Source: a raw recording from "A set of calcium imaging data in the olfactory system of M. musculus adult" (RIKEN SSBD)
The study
In vivo two-photon GCaMP imaging at several stages of the adult mouse olfactory system, comparing activity during nasal airflow (natural breathing, artificial sniffing or continuous flow) and during odors at several dilutions.

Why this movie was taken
It is one of many odor recordings, scanned as a narrow strip at about 28 Hz so that single sniff cycles can be followed. The mouse is alive and tracheotomized, with artificial sniffing at one cycle per 0.6 s (inferred). GCaMP3 is in mitral/tufted cells of the olfactory bulb; that these are dendrites in glomeruli is inferred. Odor: benzaldehyde 1:100 (inferred from the label), for 12 s. Onset is not recorded; about 55 s is inferred from other trials of the series. Both panels show the same 509 x 24 µm strip, 0.66 µm per pixel. Top: fluorescence, gray. Bottom: dF/F against the mean of 48-53 s, blurred 4 µm (black no change; red, yellow, white increases; blue, cyan decreases). 264 frames, 0.106 s apart, each the mean of 3 scans, covering 48.0-75.9 s of an 81 s recording. No motion or bleaching correction; detector offset not subtracted.

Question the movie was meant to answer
Does mitral/tufted cell calcium change during sniffing and odor exposure, and if so where, when and in which direction?

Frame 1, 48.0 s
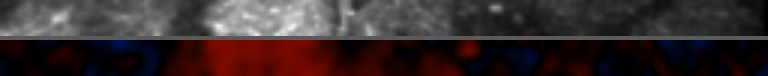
The strip cuts across what are probably several glomeruli of the olfactory bulb, where sensory axons expressing the same odorant receptor excite the apical tufts of mitral and tufted cells. These cells carry the signal on to the cortex, while periglomerular and short-axon cells shape it by inhibition. GCaMP3 sits in the mitral/tufted cells and reports calcium entering their dendrites during depolarization and spiking. The brightest patch, about 85 µm wide, fits a single glomerulus packed with tuft branches; dimmer patches flank it, separated by darker gaps that probably hold juxtaglomerular cell bodies and vessels. Resting brightness also depends on indicator level and focal depth, so it does not rank activity.

Odor is not expected until about 55 s, but the artificial sniffs already move air through the nose. In other work, airflow alone drives some glomeruli, partly because olfactory sensory neurons are mechanosensitive. Here the brightest glomerulus is moderately above its own 48-53 s mean across nearly its whole width, while its neighbors stay near baseline with weak, patchy deviations. Its tufts are therefore raised together, perhaps at the peak of a sniff-driven cycle; a single frame cannot exclude a slower fluctuation. Benzaldehyde will test which glomeruli add excitation or suppression to this background.

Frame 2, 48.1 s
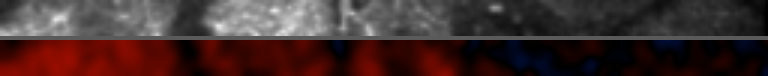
The tufts flanking the brightest glomerulus have now taken up calcium, while that glomerulus is already easing back. In about 0.1 s the left-hand territory, roughly 115 µm wide, goes from near baseline to moderately above it almost throughout, and the right-hand neighbor rises more patchily. The brightest glomerulus stays above its mean but is weaker and less even. The dark gaps barely change and the dim far-right tissue stays near baseline, so a uniform brightness shift is unlikely, though brain movement is not excluded.

The neighbors therefore were not inactive at 48.0 s; they may simply peak later in the same sniff. Glomeruli in other studies hold different sniff phases, set by receptor-neuron latency and local inhibition, and GCaMP3's slow kinetics blur the true spike timing. With odor not expected yet, airflow is the probable drive, but the same sequence must recur about every 0.6 s to show sniff locking.

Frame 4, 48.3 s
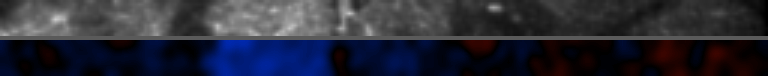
The tufts are now clearing calcium, and the glomeruli fall in the order they rose. The brightest glomerulus goes first, already slightly below its 48-53 s mean at 48.2 s while the left-hand territory is still above its own; by 48.3 s the brightest is clearly below across its width and the left and right neighbors are at or just under theirs. This preserved lag of about 0.1 s supports the earlier idea of different sniff phases, probably because receptor input to the brightest glomerulus starts and stops sooner.

A dip below the mean need not be inhibition: the reference averages whole cycles, so a trough between sniffs reads as negative. Mitral/tufted firing probably paused while pumps and exchangers removed calcium, though periglomerular inhibition could hasten this. The drop is quick for GCaMP3, so a focal shift may contribute, although the tuft branches stay in place laterally. The far-right tissue is only weakly and patchily above baseline, close to its usual flicker.

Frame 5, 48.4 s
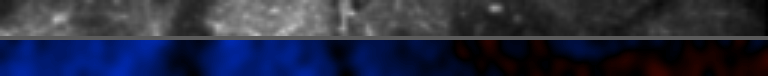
The left-hand tufts have now reached the low-calcium state that the brightest glomerulus entered a frame earlier. Their territory falls from just under its 48-53 s mean to clearly below it across nearly its whole width, and the right-hand neighbor also sinks further, mostly in the half nearer the brightest glomerulus. The brightest glomerulus has stopped falling and is, if anything, slightly less depressed, so it is probably near the bottom of its cycle.

Its high at 48.0 s and low at about 48.3 s are half of a 0.6 s sniff apart, which fits a pause in receptor input between inhalations while calcium is cleared. The staggered lows make one brightness or focus change shared by the whole strip less likely, though uneven tissue movement could still contribute. The far-right tissue stays weakly and patchily above its mean, too close to flicker to call an opposite phase. If sniffing is the drive, the brightest glomerulus should rise first, near 48.6 s.

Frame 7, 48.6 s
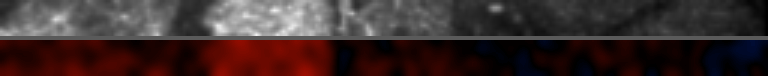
A new wave of excitation is entering the tufts, and the brightest glomerulus leads, as predicted if sniffing is the drive. Its calcium crosses to just above its 48-53 s mean by 48.5 s, while the left-hand territory is still clearly below its own and the right-hand neighbor is near baseline. By 48.6 s the brightest glomerulus is well above its mean across its width, the left-hand tufts have swung to weakly above, and the right-hand neighbor is only patchily raised.

The high returns about 0.6 s after the one at 48.0 s with the same lead of roughly 0.1 s, so sniff locking is now more likely, though one repeat is not proof and sniff-linked tissue movement could produce it too. Inhaled air probably makes sensory axons release glutamate, opening voltage-gated calcium channels in the tufts. In other work, external tufted cells and dendritic coupling synchronize a glomerulus, which could explain its even rise. The far-right tissue shows only flicker.

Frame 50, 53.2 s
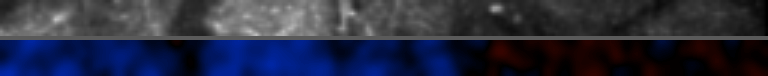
Airflow probably still drives the same glomerular rhythm, and odor has not altered it; about eight cycles on, calcium swings just as moderately, by some 14%, around the 48-53 s means of the brightest glomerulus and the left-hand tufts. The brightest glomerulus rises from clearly below its mean at 52.6 s to well above by 52.8 s, while the left-hand tufts are still low. They join it at 52.9 s, stay high at 53.0 s as it returns to baseline, and by 53.2 s both are low. The period is a steady 0.60 s and the left-hand lag averages 0.10 s, making sniff locking much more likely.

The right-hand neighbor, with about half the swing, trails the brightest glomerulus by only 0.03-0.04 s on average, an intermediate phase perhaps set by receptor latency and local inhibition. The far-right tissue shows no cycle in single frames, only a faint average one of about 2%, roughly opposite to the brightest glomerulus. Calcium falls about as fast as it rises, quick for GCaMP3, but sideways movement within each sniff is far below a micrometer and the bright process beside the brightest glomerulus barely cycles, so movement is a minor contributor unless it is in depth. This is the baseline for judging benzaldehyde.

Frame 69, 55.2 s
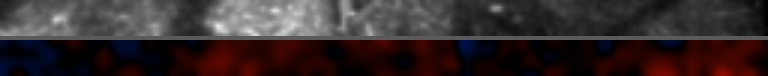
The sniff rhythm continues, and the dim tissue at the far right may now be starting to respond. The brightest glomerulus is well above its mean at 54.6 s, lowest around 55.0 s and weakly above again at 55.2 s, while the left-hand tufts stay high at 54.8 s and bottom out at 55.1 s. The right-hand neighbor is already raised at 54.6 s and outlasts the brightest glomerulus, so its intermediate phase lies mainly in its decay.

What is new is at the far right: a dim territory about 80 µm wide, beyond a dark gap, rises more coherently than before, but only to about 7% above baseline, barely over its earlier flicker of up to 5%. Near the expected odor onset, this could be benzaldehyde starting to activate a glomerulus whose receptor neurons detect it and whose mitral/tufted cells respond little to airflow alone. One frame cannot establish that; a growing or sustained rise would. Flicker remains the simplest alternative.

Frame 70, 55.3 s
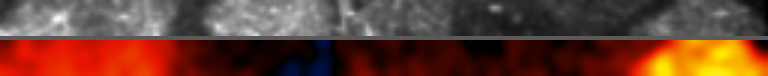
Benzaldehyde has probably reached the epithelium with this inhalation, because two glomeruli now take up far more calcium than in any earlier sniff shown. The far-right territory jumps in 0.1 s from about 7% to 65% above its mean and emerges in the raw fluorescence as a rounded, sharply bounded glomerulus. This growth supports activation over the flicker considered at 55.2 s. The left-hand tufts go from near baseline to about 30% above, twice their usual sniff peak, stopping at the dark gap.

Receptor neurons feeding both probably bind benzaldehyde and release glutamate, depolarizing the tufts and opening calcium channels. The far-right glomerulus may start a frame earlier, perhaps through more sensitive receptors, but that first step was small. Its dim baseline may inflate dF/F, so the two sizes are not directly comparable.

The brightest glomerulus is already back near baseline after only a weak rise, with a small dip at its right edge. Its airflow peak comes earliest in the sniff and was due at 55.2 s, so its turn may have passed before odor arrived; insensitive receptors or lateral inhibition are alternatives that one cycle cannot separate.

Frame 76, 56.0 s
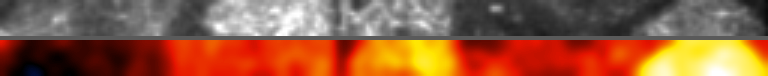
Benzaldehyde now recruits every glomerulus in the strip within one sniff, but staggered. After the far-right and left-hand territories, the right-hand neighbor surges at 55.4 s, its tuft branches standing out in the raw fluorescence, and the brightest glomerulus follows, peaking near 55.6-55.7 s. Its rise begins at 55.4-55.5 s, when its airflow rhythm would have been near a trough, so this is added excitation and not an ordinary sniff peak.

The brightest glomerulus led during airflow and comes last in this first odor response. Odor may have arrived after its early turn in the sniff; otherwise its receptors may bind benzaldehyde weakly and need longer to reach threshold, or early inhibition from its neighbors may delay it. Later sniffs should show whether the delay lasts.

Calcium clearance differs too. The left-hand tufts are near baseline by 56.0 s, perhaps because receptor input has fallen or feedback inhibition cut it short, while the brightest glomerulus and its right-hand neighbor remain raised. The far-right glomerulus falls, then surges again at 56.0 s, about 0.6 s after its first peak, so its odor drive is probably renewed by each inhalation. The weaker rise in the darker tissue may be sparse dendrites or scattered light.

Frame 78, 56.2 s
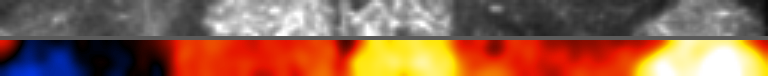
The second odor inhalation splits the glomeruli: three remain excited while the left-hand tufts lose calcium. Far-right calcium climbs further by 56.1 s and holds. The right-hand neighbor, at first strongest in its right half, surges across its width by 56.2 s, probably as renewed receptor input recruits the whole tuft. The brightest glomerulus dips at 56.1 s but stays over 20% above its mean and begins to recover at 56.2 s, about where its airflow rhythm would also be turning upward.

The left-hand tufts sink smoothly through baseline: their left part slips about 9% below while their right part only reaches baseline. These levels still lie within the airflow swing, so suppression is not yet shown. More telling is that calcium fell straight through 55.9-56.0 s, when a sniff peak was due, with no second upswing although the other glomeruli were driven again. Receptor neurons may have adapted, or periglomerular or short-axon inhibition recruited by the first burst may outweigh their drive. Opposite changes argue against uniform brightening. Whether this is lasting suppression needs the next sniffs.

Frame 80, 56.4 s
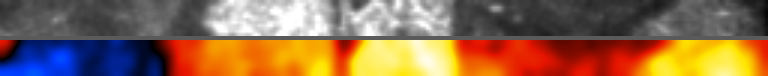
The odor-excited glomeruli are taking turns within the sniff: far-right calcium is clearing while the brightest glomerulus and its right-hand neighbor load more. The brightest one rises across its whole width to about 60% above its mean by 56.3 s and holds, and both halves of the neighbor strengthen together. The far-right glomerulus declines from its 56.0-56.2 s peak but stays more than 80% raised, so it probably carries calcium over between inhalations.

The brightest glomerulus's high also fits its airflow timing (52.8, 54.6 s), so its late start may have been confined to the first odor sniff; later cycles should decide.

The left-hand tufts fall further, to about 17% below their mean in their left part and 7% in their right, the drop spreading up to the dark gap. By 56.4 s their earlier rhythm predicted a climb back toward baseline, so continued decline strengthens the case for suppression, by lateral or feedback inhibition or by loss of receptor input through adaptation. Focal shift remains possible, and a missing peak near 56.5 s would be stronger evidence of suppression.

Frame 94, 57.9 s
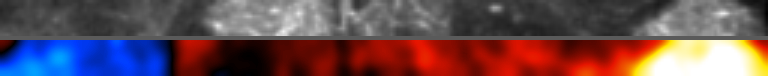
Benzaldehyde has sorted the glomeruli into distinct states after the first bursts. The left-hand tufts are now continuously suppressed: calcium stays clearly below their mean throughout 57.2-57.9 s, with their sniff rhythm cut to about a tenth or less while the other glomeruli still cycle. Either lateral or feedback inhibition overrides their airflow drive or their receptor input has collapsed; in other work, mitral/tufted suppression is nearly always accompanied by reduced glutamate input (PMC8059884). Losing only their rhythm makes shared focal movement a weaker explanation.

The far-right tufts now cycle strongly around a high level: they ease to a low of about 80% above their mean around 57.5-57.7 s and surge to about 140% by 57.9 s, much as in the two sniffs before. Each inhalation probably renews strong receptor input before calcium clears.

The brightest glomerulus and its right-hand neighbor have lost much of their odor excitation, probably through adaptation or inhibition. The former swings from near baseline to about 40% above, still over twice its airflow peak, cresting around 57.5-57.7 s, nearly opposite to the far-right tufts. That matches its airflow timing, so its delay was limited to the first odor sniff.

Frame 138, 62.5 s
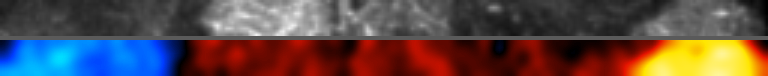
Benzaldehyde has settled the circuit into a sustained pattern, with suppression, sniff rhythm and odor excitation side by side. The left-hand tufts sink from about 24% below their mean at 57.9 s to about 34% below and stay there through the whole sniff cycle, 61.9-62.5 s. Ongoing periglomerular or short-axon inhibition, or receptor input that has adapted away, could keep them from firing. General bleaching is unlikely, because the brightest glomerulus still rises above its mean.

That glomerulus keeps part of its odor excitation as larger sniff bursts: it falls just below its mean at 62.1-62.2 s, as before odor, but reaches almost 30% above it at 62.4 s, twice its airflow peak, exactly 24 cycles of 0.6 s after its 48.0 s high. Each inhalation thus probably carries odor drive on top of airflow. The right-hand neighbor also swings nearly twice as far as before odor. It now rises with the brightest glomerulus, its earlier lag gone, and falls only to weakly above its mean.

The far-right tufts still peak later, around 62.0-62.1 s, but somewhat less strongly than at 57.9 s, and remain about 60% raised even at their 62.4 s low. Receptor adaptation or growing inhibition probably trims this drive without ending it.

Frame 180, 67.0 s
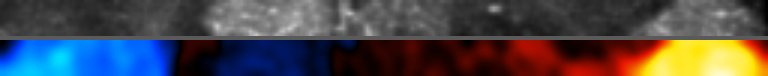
Benzaldehyde probably still holds the circuit in the same divided state, with no odor-off change yet, although a 12 s pulse begun near 55 s should be ending about now. Left-hand calcium remains at its 62.5 s low and nearly flat through the whole cycle. Suppression has therefore plateaued rather than deepened, which fits maintained periglomerular or short-axon inhibition or persistently reduced receptor input better than progressive bleaching.

The brightest glomerulus and its right-hand neighbor again load calcium together at 66.6-66.7 s, 31 cycles of 0.6 s after the 48.0 s high. Both swing as far as around 62 s, the neighbor between about 3% and 29% above its mean, so their residual odor drive is steady and no longer fading.

The far-right tufts stay strongly raised but dip at 66.6-66.7 s and recover by 66.9 s, almost opposite to that pair. Odor transduction probably delays their drive within each sniff. Their peaks and lows have both slipped slightly since 62 s while the swing between them is unchanged, which suggests slow adaptation. Their drop within 0.1 s is fast for GCaMP3, so focal movement may add to it. Recovery or rebound in the left-hand tufts would help reveal odor offset.

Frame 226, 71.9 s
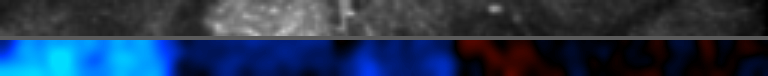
Benzaldehyde drive ends early in this interval, and the circuit passes through a last burst and an undershoot. The far-right tufts miss the surge due near 67.5 s and fall from about 100% above their mean at 67.0 s to under 10% by 67.9 s. Faint sniff-locked bumps, shrinking from 19% to 11%, persist until about 70 s, probably from lingering odor, before pumps and exchangers restore baseline. The right-hand neighbor gives one enlarged, prolonged burst at 67.2-67.3 s, about 41% instead of 29%, perhaps released briefly from inhibition or driven by an off response.

The airflow-driven glomeruli then sink below their means. The brightest glomerulus cycles at about two thirds of its pre-odor swing around a level some 15% low, deepest near 70 s, and recovers until its peak is weakly above the mean at 71.4 s. The right-hand neighbor stays about 13% low with its rhythm cut to about a third.

The left-hand tufts neither recover nor rebound; they step down slightly at 67.5-67.7 s and lie flat about 40% below. Suppression outlasts far-right excitation and spreads to glomeruli that odor had excited, so ongoing odor drive cannot sustain it. Adapted receptor neurons, lingering inhibition or calcium-activated potassium currents could. Sideways drift is under a micrometer; drift in depth or some bleaching remains possible.

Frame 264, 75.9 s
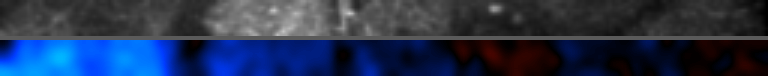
The circuit is partly returning to its airflow-driven state, but recovery is uneven. The brightest glomerulus is back to its full pre-odor swing. The right-hand neighbor, below its mean and almost without rhythm at 71.9 s, cycles visibly from 72.6 s and regains most of its swing: its calcium rises from below baseline to weakly above at 75.6 s, together with the brightest glomerulus, and both are low again by 75.9 s. That peak comes 46 cycles of 0.6 s after 48.0 s, so airflow probably still paces both. Over these cycles the neighbor again trails by roughly 0.03 s, as before odor. Its tufts are therefore responsive again, perhaps as inhibition fades or receptor neurons recover from adaptation.

The left-hand tufts remain strongly below their mean but climb from about 39% to 32% below, and their sniff rhythm is returning: small upswings near 72.7, 73.3, 73.9, 74.5, 75.0 and 75.7 s grow cycle by cycle to several percent and follow the brightest glomerulus by roughly 0.1 s, as before odor. Renewed, correctly timed modulation argues against bleaching or simple drift and fits slow release from suppression.

The far-right tufts stay near baseline, with little more than flicker, supporting the end of benzaldehyde drive. Excitation thus cleared well before suppression, whose full recovery lies beyond these frames.

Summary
Sensory axons excite mitral/tufted tufts within glomeruli while local interneurons inhibit them; GCaMP3 reports the resulting dendritic calcium. Before odor, airflow probably drove a 0.60 s rhythm: the brightest glomerulus led, its right-hand neighbor trailed by 0.03-0.04 s and the left-hand tufts by 0.10 s, while the far-right glomerulus showed only a faint cycle of about 2%.

Around 55.2-55.3 s benzaldehyde probably arrived, exciting all four territories within a sniff, the brightest glomerulus last. They then diverged. The left-hand tufts slipped below their mean from 56.2 s and stayed there. The brightest glomerulus and its right-hand neighbor lost most of their first excitation by 57.9 s but kept enlarged sniff bursts, peaking near 30% above their means. The far-right tufts remained strongly raised, renewed by each sniff.

Odor drive ended near 67.0-67.5 s, about 12 s after onset: far-right calcium missed its next surge, collapsed within a second and faded in small sniff-locked bumps until about 70 s. The brightest glomerulus and its neighbor then undershot their means with weakened rhythms (68-71 s) and largely recovered by 75.6 s, while the left-hand tufts stayed low at 75.9 s with a small rhythm returning.

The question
Yes, calcium changes, and this movie answers where, when and in which direction clearly. During airflow, three territories rise and fall by about 7-14% with each probable sniff (48.0-55.1 s). During odor, the far-right glomerulus is strongly raised from 55.3 to about 67 s; the brightest glomerulus and its right-hand neighbor burst (55.4-57.5 s) and then hold larger sniff swings; the left-hand tufts rise briefly, then fall (55.3-57.9 s). Three further trials of the same field repeat this sequence.

The cause is only partly answered. Sniff and odor timing were inferred and there is no blank-air trial. Sideways movement is below a micrometer and too small with each sniff to explain the rhythm, but movement in depth was not measured.

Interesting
1. The left-hand tufts switch from an odor burst to suppression within about a second, and it outlasts the odor by over 8 s. Drift or bleaching is unlikely to be the main cause: the drop repeats in three further trials, each of which starts at nearly the same brightness and rhythm, and a correctly timed sniff rhythm reappears from about 73 s. Adapted or reduced receptor input, lateral inhibition and intrinsic potassium currents remain; in other work, mitral/tufted suppression is nearly always accompanied by less glutamate input (PMC8059884). Imaging receptor axons and tufts together, then blocking GABA receptors, would separate these.

2. The far-right glomerulus barely follows airflow, yet responds most persistently to odor. Its peaks and lows both sink slowly during the pulse, from about 140% and 80% to 120% and 60% above its mean, with no loss of swing. Its receptor neurons may be weakly mechanosensitive, highly benzaldehyde-sensitive and slowly adapting. Moderately sure; vary airflow and concentration separately while recording sniff pressure.

3. The right-hand neighbor trails the brightest glomerulus by 0.03-0.04 s during airflow, peaks with it or slightly ahead during odor, and trails again afterward. Fitting all cycles shows the same shift in three further trials, so odor probably alters relative timing reversibly, through receptor drive or inhibition. The shift is shorter than one frame; faster imaging and blank trials would test it.

